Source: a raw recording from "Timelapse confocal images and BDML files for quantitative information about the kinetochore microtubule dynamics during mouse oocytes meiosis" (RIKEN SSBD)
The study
The authors film live mouse oocytes in meiosis I to learn how Aurora B/C kinase and PP2A-B56 phosphatase regulate the attachment of kinetochores to microtubules.

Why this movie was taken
It is one of a series of oocytes filmed to follow kinetochores and chromosomes in an experiment with the Aurora B/C inhibitor AZD1152. The archive labels every oocyte as treated, but untreated controls may be included, so this oocyte's treatment is unconfirmed; dose and time of addition are unknown. Green is mEGFP-CENP-C (kinetochores), red is H2B-mCherry (chromosomes); microtubules are not labelled. Single panel: confocal maximum projection of 17 planes 1 µm apart, so depth is lost. It covers a 30 µm field around the chromosomes, not the whole oocyte; 0.059 µm per pixel. There are 121 time points in four joined segments; interval and real times are unknown. Files were reversed to play forwards (order inferred). The field seems to be re-centred during imaging, so sudden whole-field shifts are probably not chromosome movement, and chromosomes can leave the imaged volume. Contrast is fixed, without registration or bleaching correction; faint speckle is noise.

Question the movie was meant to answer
How do the chromosomes and their kinetochores change in shape, position and arrangement over the recorded part of meiosis I?

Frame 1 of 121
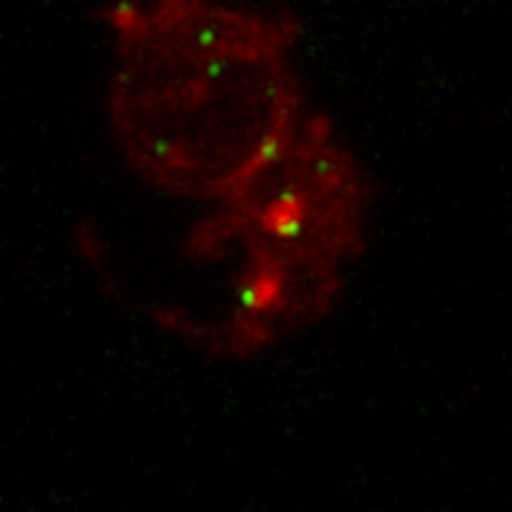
A mouse oocyte enters meiosis I with 20 bivalents, each a pair of homologous chromosomes held together by crossovers and arm cohesion. CENP-C marks the inner kinetochore on each centromere, and H2B marks the chromatin. Normally, after the nuclear envelope breaks down, the bivalents condense and a spindle assembles without centrosomes. Each pair of sister kinetochores acts as one unit, so homologues are pulled toward opposite poles. From other work, Aurora B/C phosphorylates kinetochores to destabilise wrong microtubule attachments, and PP2A-B56 opposes this so that correct ones can hold. The series asks what happens when Aurora B/C is inhibited, though this oocyte may be a control.

Here the oocyte is probably in late prophase I, in the germinal vesicle or close to its breakdown. Its chromatin is still diffuse, with no separate bivalents, and wraps a round H2B-poor space roughly 10 µm wide, most likely the nucleolus; a second dark space lies beside it. Two compact H2B masses with CENP-C at their edges look like chromocentres, where pericentromeric heterochromatin gathers. Only about ten CENP-C foci are seen, far fewer than 40 sister-kinetochore pairs, so centromeres are probably clustered, although some may lie outside the imaged volume. Nothing yet suggests spindle-driven organisation.

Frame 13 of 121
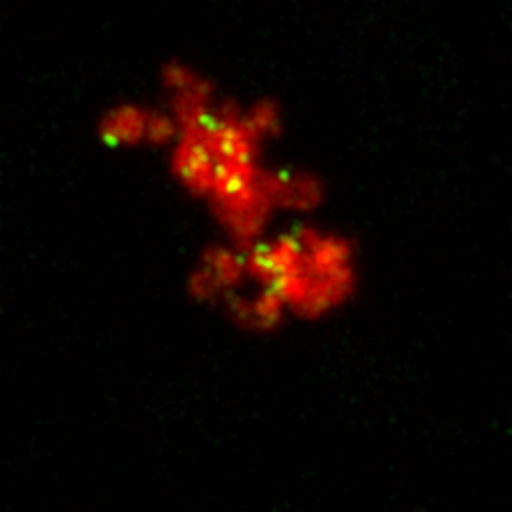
The oocyte has probably now gone through germinal vesicle breakdown and begun turning diffuse chromatin into compact chromosomes. The change comes in two phases. Up to frame 7 the H2B shell stays around the round space while the chromatin around the second one thins into strands. By frame 9 the shell has collapsed into a dense mass, which fits nucleolar disassembly and supports the earlier reading of that space. CDK1 activation, driving condensin loading and envelope breakdown, is the likely cause, but neither is imaged.

Compaction then continues more gradually. Loops around the second space close to a small gap, and the chromatin forms two lumpy, connected masses. One protruding arm shortens and thickens with CENP-C at its tip, as expected for telocentric mouse chromosomes. CENP-C now resolves into perhaps twenty foci, so centromere clusters are probably opening, although chromatin drawn into the imaged volume could also add foci. Individual bivalents remain unresolved, and no spindle axis is evident.

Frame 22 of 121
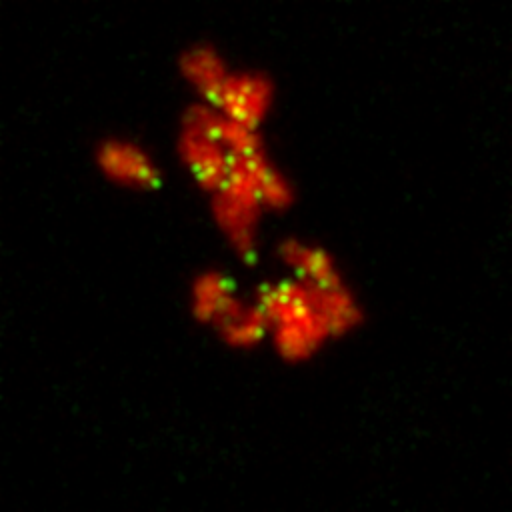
The oocyte's chromatin is resolving into separate chromosomes, as expected of early prometaphase. The arm that protruded at frame 13 now looks like a whole bivalent: the CENP-C at its tip resolves clearly into two foci by frame 16, and the body leaves the main mass by frame 20 as a compact oval. Elsewhere, lobes sharpen and CENP-C resolves into nearly forty foci. That is about the number expected from 20 bivalents with two sister-kinetochore pairs each, so almost the whole set is in view, and centromere declustering is likelier than chromatin entering the volume.

Kinetochores also become more inward-facing. The freed bivalent gradually turns until both foci point toward the main group, and many lower-group kinetochores line the side facing the upper one. The chromatin bridge between groups thins, leaving a tapered arm ending near a CENP-C focus, possibly under tension, though projection could align them.

In other mouse oocytes, early microtubules gather kinetochores inward with arms outward, so this probably reflects initial microtubule contacts. Both foci sharing one end argues against stable biorientation of that bivalent.

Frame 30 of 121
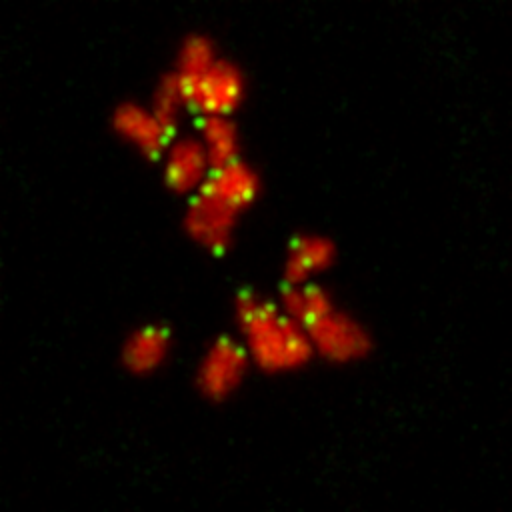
The oocyte's lower chromosome group is separating into individual bivalents that spread around an open centre. The connected left-hand lobes round into two ovals by frame 27; a clear gap opens by frame 29 and widens. A bivalent on the opposite flank also detaches. The outermost oval ends several micrometres farther from the upper group's lowest kinetochore.

Both ovals keep paired CENP-C foci on their inward faces, with chromatin pointing outward, so their homologous kinetochores still share one side rather than being stably bioriented. In other mouse oocytes, a growing microtubule ball carries chromosomes to its surface in this orientation before a prometaphase belt forms; that is probably happening here, with continued condensation helping separation.

The upper group remains crowded, though another compact body emerges beside it. The bivalent freed earlier approaches this group in projection. The tapered arm becomes broader and blunter, weakening the earlier suggestion that it was under tension.

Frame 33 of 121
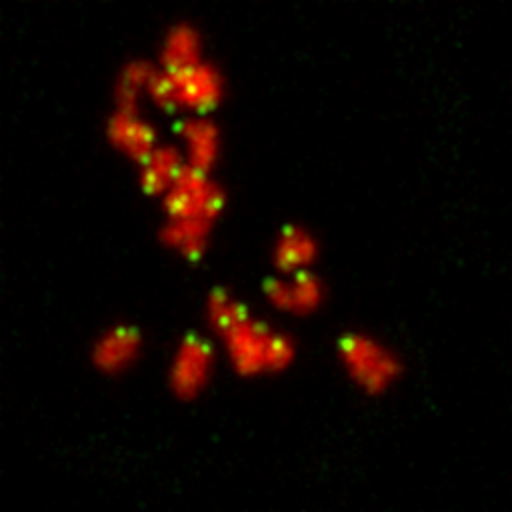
The lower chromosomes keep spreading around their open centre, and the oocyte still seems to be in early prometaphase. On the flank opposite the two ovals, one bivalent separates from its neighbours by frame 31 and travels steadily outward, about 1 µm per frame. Its kinetochores end almost 5 µm from the nearest bivalent's upper kinetochore, up from under 2 µm.

It moves chromatin-first, with both CENP-C foci trailing on the inward end. A poleward pull on those kinetochores would not give this direction, so outward pushing on the arms by growing microtubules or chromokinesins is more likely, in line with the microtubule-ball idea.

Its departure reveals a neighbouring U-shaped bivalent with one CENP-C focus on each tip and chromatin curving outward. The foci part only slightly, from about 1.4 to 1.9 µm, and the body stays bent, so the homologues show no clear stretch.

In the upper group, a thin chromatin strand bows outward and outlines a small gap. This may be local spreading too, but overlap in projection leaves it uncertain.

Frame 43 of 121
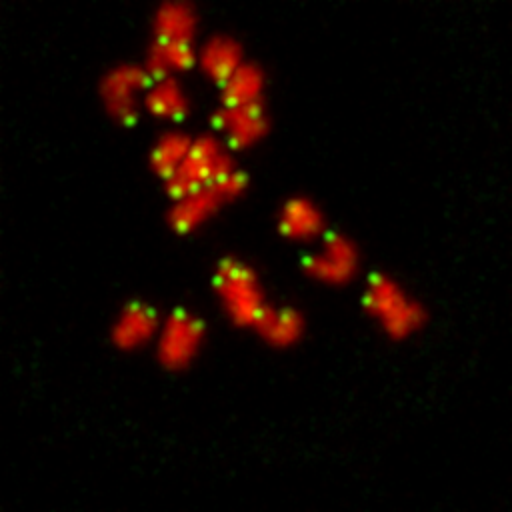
The oocyte's crowded upper group now opens into individual bivalents, as the lower group did earlier, so early prometaphase continues. Its bowed strand comes free at one end by frame 38, showing it to be a C-shaped bivalent rather than an overlap artefact, with CENP-C at both tips by frame 43. A gap then isolates a compact middle cluster, and between frames 41 and 43 the rest quickly spreads around a second open centre. Many kinetochores line that space, with chromatin outside, probably reflecting microtubules growing locally among them.

Steady outward spreading below has stopped: the flank bivalent's nearer kinetochore now moves back and forth about 3–4.5 µm from its U-shaped neighbour's, and the two ovals draw closer. Growth of the microtubule mass may be giving way to rearrangement. These bivalents still hold both kinetochores on one side, and the U-shaped one stays about 2 µm between foci, so sustained stretching is absent. One elongated body edging the middle cluster has foci at opposite ends, about 4 µm apart; it may be an early bipolar attachment, but neighbours overlap it.

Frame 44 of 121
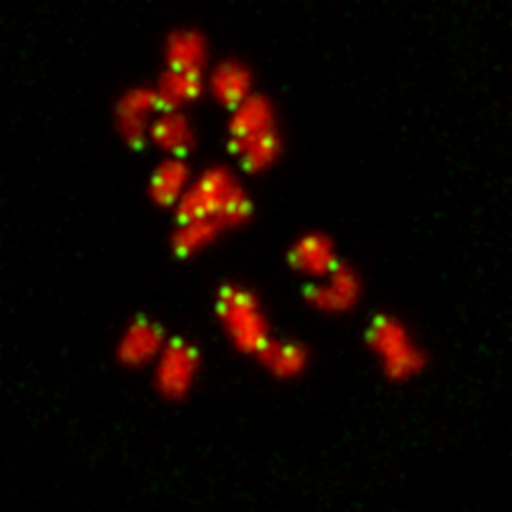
Early prometaphase continues, with bivalents moving individually but gaining no sustained stretch. The whole set appears about 1.7 µm displaced in one step; since nearly every chromosome shares this, it is probably field re-centring, and only relative movements are informative.

The oocyte's compact middle cluster loosens as an oval bivalent comes away from its flank. A thin seam becomes a clear gap, and the bivalent edges toward the upper group with both CENP-C foci still on one side. Below, the left oval shifts about 1 µm relative to its partner, and a small bivalent closes up against the U-shaped one. The flank bivalent lies about 4.3 µm from that neighbour, still within the range over which it has been moving back and forth.

These uncoordinated steps probably reflect brief, changing microtubule contacts. The U-shaped bivalent's foci stay about 2 µm apart, and the candidate bipolar body's remain a little over 4 µm apart, so that attachment is neither strengthened nor ruled out.

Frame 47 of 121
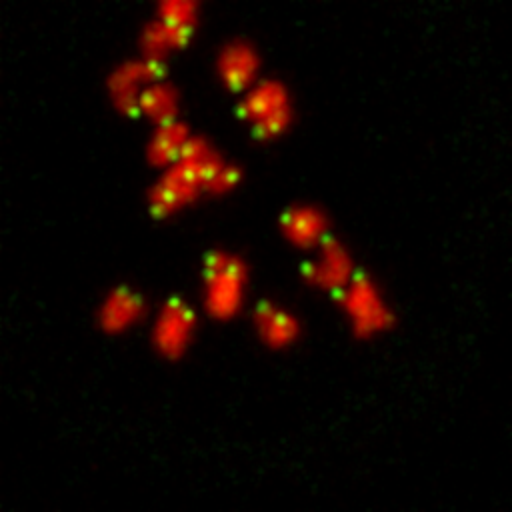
The oocyte's bivalents keep rearranging individually, while the lower ones even out into an arc with most kinetochores facing inward. At the bottom of the arc a small bivalent, joined until now to the bright central body, separates cleanly by frame 47, and the two ovals also draw slightly apart. The flank bivalent reverses: it approaches the U-shaped one in steps, closing from about 4.3 to 2.9 µm, kinetochores first, as its own CENP-C foci widen from about 0.9 to 1.6 µm. That direction fits kinetochores now being pulled inward along microtubules, although both still share one side.

The upper opening widens by roughly 1.5 µm as its two flanks separate, probably because microtubules keep pushing between them. The oval that had come away meets the middle cluster again, at least in projection.

The candidate bipolar body looks weaker: two foci now lie about 1 µm apart at one of its ends, so its distant ends may belong to different bivalents. The U-shaped bivalent remains unstretched. The upward shift shared by all chromosomes is probably re-centring, and it clips the uppermost one.

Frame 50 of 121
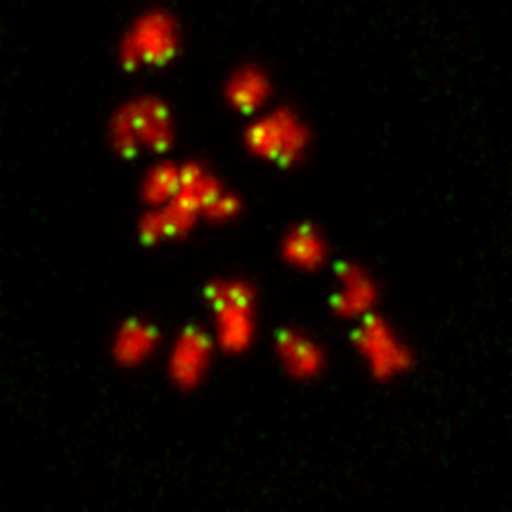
The oocyte's bivalents keep separating and reorienting without visible stretch, so stable biorientation still seems absent. The upper chromosomes, joined into a column at frame 47, divide into three groups. The uppermost chromatin parts from the C-shaped bivalent, leaving a gap over 1 µm wide, while the C-shaped bivalent and its neighbour come away from the middle cluster. Local microtubule growth and changing attachments could drive this.

The oval bivalent beside the U-shaped one turns steadily, its CENP-C axis swinging by about 80° toward the upper group in projection while its foci stay about 1 µm apart. It also draws away from the U-shaped bivalent, probably through kinetochores switching microtubule contacts. The U-shaped bivalent rotates too, its foci still 2 µm apart. The flank bivalent's foci narrow from 1.6 to about 1.2 µm, so their earlier widening was not sustained tension.

The paired foci at the candidate bipolar body's end persist, further weakening that reading. The central lower body resolves four foci, probably two overlapping bivalents. The shared field shift restores the clipped chromatin to view.

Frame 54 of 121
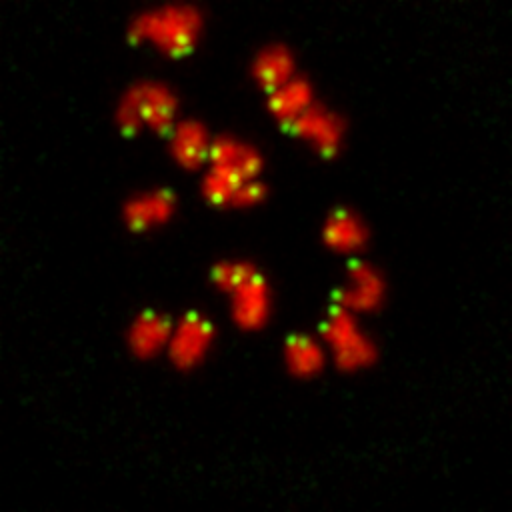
The oocyte's middle cluster is breaking up, and one bivalent emerging from it gives the best evidence so far of opposed kinetochores. It lengthens from the cluster's edge to frame 52, its CENP-C foci parting from about 1.5 to 2.9 µm. It is free by frame 53, as a bar with a focus at each end, and shortens slightly to about 2.5 µm. This could be homologues pulled in opposite directions, then partly relaxing, but rotation in projection could also lengthen it. The paired foci at the candidate bipolar body's end thus belonged to this bivalent, so the earlier 4 µm span probably joined neighbours.

An oval also separates from the cluster, and a lobed body in the upper group lengthens into what look like two bivalents, end to end.

The flank bivalent keeps moving inward kinetochores first, closing from about 2.3 to 0.9 µm from the U-shaped bivalent's kinetochore. Both keep their spacing between foci, suggesting individual microtubule-driven movements rather than a shared spindle axis.

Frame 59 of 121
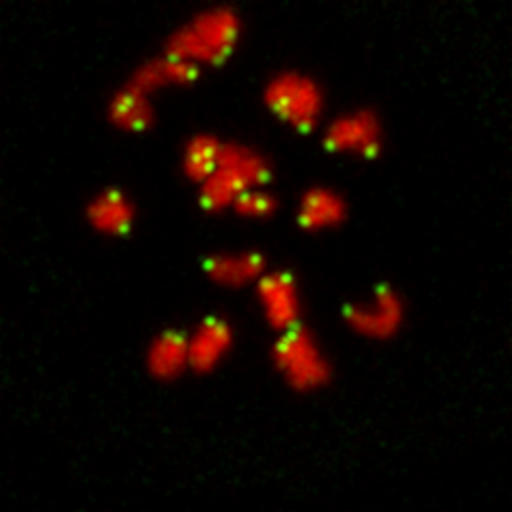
Two of the oocyte's bivalents now look pulled lengthwise, so opposed forces on homologous kinetochores may be building, though only locally. The lower central body separates into two bivalents, confirming the suspected overlap. One is a short bar whose CENP-C foci part steadily from about 1.3 to 2.8 µm as its H2B thins. Above, the C-shaped bivalent uncurls from frame 56, and its likely tip foci spread from about 2.6 to over 4 µm, leaving a compact neighbour with its own foci. Rotation into the projection plane could contribute to both, but the straightening and thinning favour pulling.

The earlier best candidate shortens: its foci close from 2.4 to about 1.5 µm by frame 58, then reach 2 µm. Its axis swings by about 60° in projection over the same frames, so the whole bivalent is turning, and tilt may explain the shortening as well as lost tension. Either way it has no stable bipolar hold yet.

The flank bivalent leaves the U-shaped one and overlaps the small bivalent, while both left ovals keep their kinetochores on one side. Attachments thus probably remain changeable, without a common spindle axis.

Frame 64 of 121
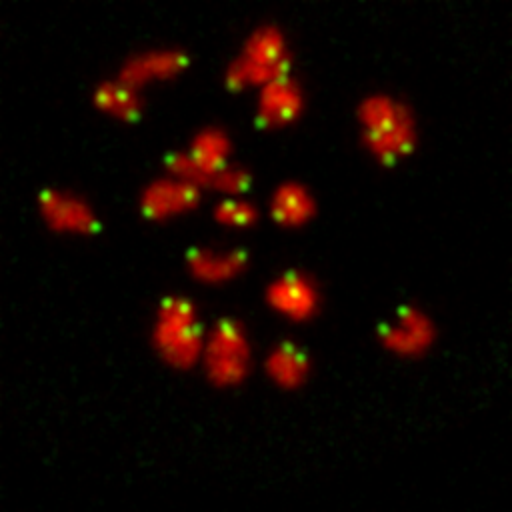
Stretch is becoming more persistent in a few of the oocyte's bivalents, so opposed pulling on homologous kinetochores looks likelier. The isolated bar-shaped bivalent keeps turning, by another 40° or so, as it lengthens: its CENP-C foci part from about 2.0 to 3.3 µm by frame 62 and hold near 3.5 µm at opposite ends. The C-shaped bivalent keeps a 4–5 µm span, its lower tip hard to tell from its neighbour's foci. As the middle cluster loosens, it reveals a bar whose foci peak near 3.6 µm before returning to about 2.6 µm, and a thin body spanning about 4.6 µm, though overlap obscures its middle. The axes of these elongated bodies spread over roughly 60°, so each seems to be pulled locally, without a shared spindle axis.

Elsewhere attachments probably remain changeable. The lower bar bends into a U, weakening its earlier stretch reading, and the U-shaped bivalent's foci narrow to about 1.5 µm. One overlapping lower bivalent moves toward the ovals, all with kinetochores still inward. Above, a rounded body splits into two bivalents that quickly move apart.

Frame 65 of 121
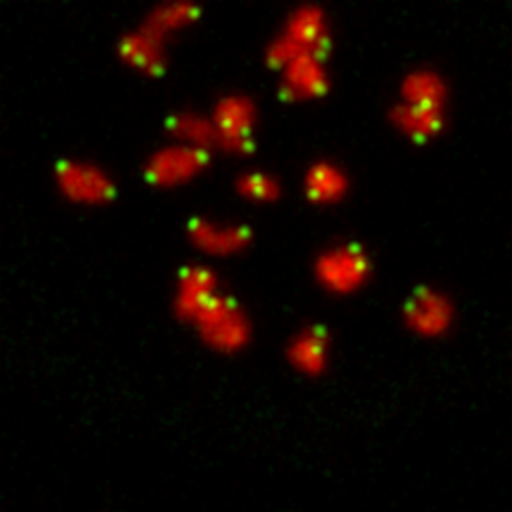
Opposed pulling on homologous kinetochores probably persists in a few of the oocyte's bivalents while others keep reorienting. The bar beside the middle cluster lengthens again, its CENP-C foci parting from about 2.6 to 3.2 µm, and the isolated bar holds near 3.3 µm. The lower bent bar hardly opens, staying near 3 µm. The axes of these bars still differ by more than 50° in projection, so no common spindle axis organises them yet.

After discounting a shared displacement of about 2 µm, probably re-centring, the brightest lower bivalent moves outward by about 1.7 µm. Its kinetochores turn from the top toward that outward side, which fits a microtubule pull better than pushing on its arms. One oval swings back against its partner with kinetochores still on one side, and the U-shaped bivalent's foci narrow from 1.6 to about 1.1 µm.

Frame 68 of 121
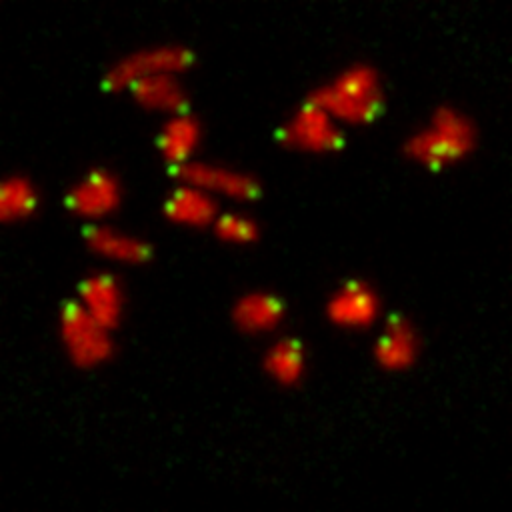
The oocyte now holds several bivalents with opposed kinetochores, but their attachments still change. The thin body in the middle cluster emerges as one straight bar about 5 µm between CENP-C foci, resolving the earlier doubt about overlap. The lower bent bar straightens, stretching from about 3.1 to 3.5 µm, and the C-shaped bivalent reaches roughly 5 µm while its neighbour lengthens to 3.1 µm. Three of these lie within about 10° of one another, but the C-shaped one is tilted differently, so any shared axis is at most local. Meanwhile the isolated bar shortens to about 2.3 µm before being clipped, and the bar beside the cluster rounds up to 2 µm, which looks like lost tension, unless tilting shortens them in projection.

Other bivalents travel kinetochores first. A central oval passes its small neighbour, and another leaves the left ovals toward the opposite flank, fitting pulling or motor-driven gliding along microtubules. The lower-left bivalents move outward together, perhaps because the unseen microtubule array is spreading.

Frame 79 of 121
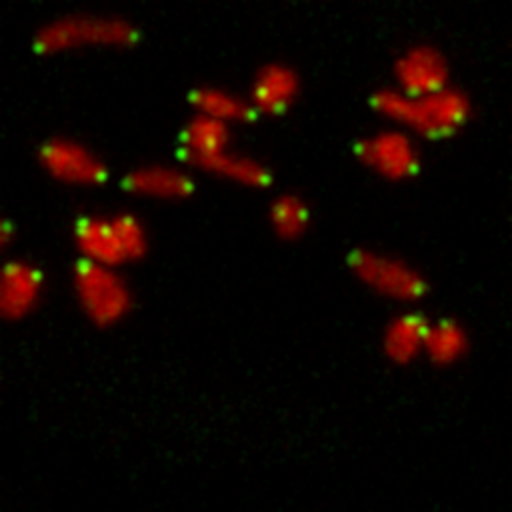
A shared spindle axis now seems to be emerging across the oocyte's chromosomes. Seven elongated bivalents spread over the whole group have CENP-C axes within roughly 35° of one another. The clearest new recruit is the former U-shaped bivalent, now on the lower right flank. Its foci, about 1.5 µm apart on one side at frame 68, part to about 4.2 µm at opposite ends as its H2B thins, and its axis swings by about 80° to match the others, fitting capture by opposed microtubules. The bivalent that had rounded up beside the cluster stretches again, from 2.0 to 3.5 µm, mostly after frame 77. Tilt could contribute to either.

Bivalents with both kinetochores on one side still travel far, roughly along this axis. The brightest lower one probably crosses about 15 µm leftward, its kinetochores turning to lead, while an oval passes it kinetochores first and goes about 7–8 µm the other way. Opposite transport suggests two poles pulling or motor-driven gliding. No metaphase plate has formed.

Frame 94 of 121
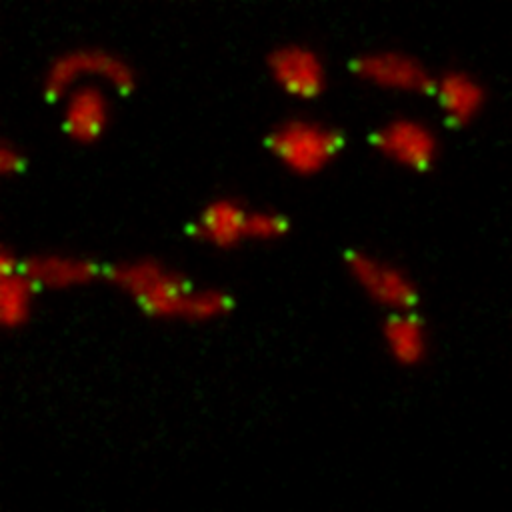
A shared spindle axis is strengthening among the bivalents still in view. At frame 82 a re-centring step cuts off the left side of the oocyte's chromosome set: nearly 30% of the H2B signal is lost at once and only partly returns by frame 94, so the whole arrangement cannot be judged here.

In the upper middle pair, the rounded bivalent spreads its CENP-C foci from about 1.3 to 2.7 µm, until they flank its chromatin parallel to the bar it overlaps. One lower-right bivalent opens from a one-sided pair to about 4 µm between frames 87 and 91, then can no longer be followed confidently. Both fit capture by opposed microtubules. The thin bar stays stretched at 5–6 µm, so its tension probably lasts.

An oval, probably the same one throughout, crosses about 9 µm between frames 87 and 91, past the short bar and onto the thin bar, its kinetochores mostly leading. Known from other cells, the motor CENP-E can slide kinetochores along microtubules before biorientation (PMC4282051); something similar may be happening here.

Attachments still vary: when the C-shaped bivalent returns to view it is bowed, its foci about 4.3 µm apart instead of nearly 6. The visible bivalents remain scattered along the axis, with no metaphase plate.

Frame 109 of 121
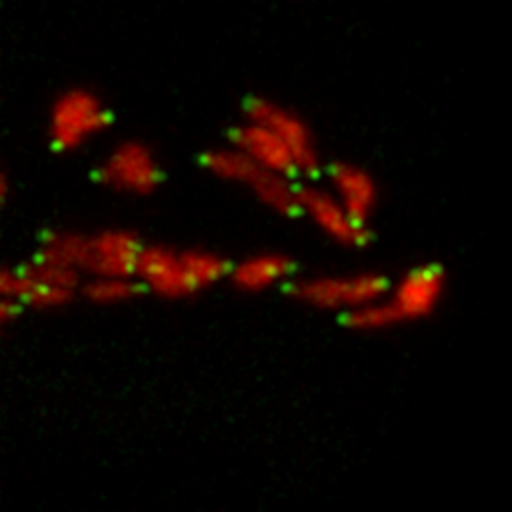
The oocyte is drawing its scattered bivalents into bundles along the spindle axis, while attachments remain reversible. The lower bivalents now form a nearly continuous, end-to-end file with most CENP-C foci along its length, joined by the upper middle pair and running beyond the field at its left end. Five upper bivalents gather by frame 109, tilted roughly 30–45° to the file, so the shared axis is not uniform. The two bundles converge on one side, but other bivalents already lie beyond that point, so it need not mark a pole.

The uppermost one-sided bivalent reorients quickly, its foci parting from about 0.9 to 3.3 µm by frame 97. The C-shaped bivalent does the opposite: its foci collapse from 4.3 µm to under 1 µm by frame 99. It then probably travels about 9 µm, kinetochores first, into the upper group, consistent with one attachment releasing and the other pulling. The former U-shaped bivalent also collapses, from about 4.4 µm to under 2 µm by frame 99, then probably presses against a neighbour at the file's right end. Tilt could exaggerate these changes. Bivalents remain spread along the axis, without a metaphase plate.

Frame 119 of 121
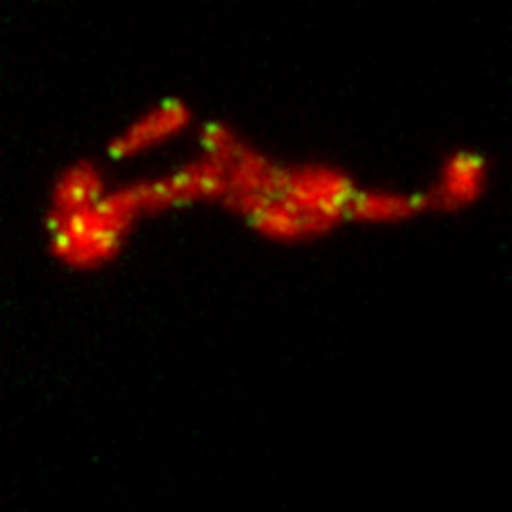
The oocyte's chromosomes are being drawn into one continuous array with clusters at both ends. Bivalents from the upper bundle fold onto the file by frame 114, forming a dense central mass, and the rounded bivalent beside them stretches its CENP-C foci from about 3.6 to nearly 6 µm before joining too. Converging spindle fibres probably zip the bundles together. The uppermost bivalent becomes a slim bar, its foci reaching about 5 µm and then about 4.2 µm, so opposed pulling strengthens but still fluctuates.

At the right end, several CENP-C foci line the outer face by frame 116 with H2B trailing inward, probably pulled toward a pole. The left cluster enters view mainly through re-centring, so when it formed is unknown.

The stretch toward two ends could be an anaphase in which homologues trail behind. Unsegregated chromosomes drawn near the poles could look the same, and the persistence of at least one two-ended bivalent shows that not every homologous pair has parted. The array spans at least 29 µm at frame 117, where its left end is cut off, and then shortens from about 27.5 to 26 µm by frame 119, though tilt could contribute.

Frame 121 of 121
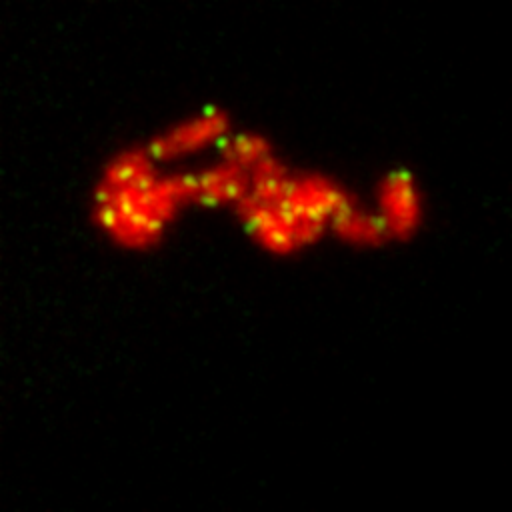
The oocyte's chromosome array contracts quickly along its length and no clean segregation is visible. It shortens from about 26 to 20 µm over two frames, and the two end clusters come about 7 µm closer together. That is the reverse of a normal anaphase, in which the groups keep parting.

The contraction could reflect a collapsing or shortening spindle, or the array turning into depth. It could also be the recoil of a failed division. In mouse oocytes with Aurora B and C both disrupted, and in those given high doses of inhibitors including AZD1152, cytokinesis fails; in the former, homologues separate and the polar body forms and is then retracted (PMC3937256). The uppermost bar keeps its CENP-C foci about 4 µm apart, so uniform tilt alone explains the contraction poorly, and at least this pair has not parted. The bivalent linking the right cluster relaxes instead: its foci close from 3–4 µm to about 2 µm as it bends, consistent with lost tension. The right cluster moves inward with its brightest kinetochores facing sideways, so no strong poleward pull is evident there now.

The recording ends without a metaphase plate or clean homologue separation. That may reflect poor error correction, but with treatment and timing unconfirmed, it cannot be attributed to Aurora B/C inhibition.

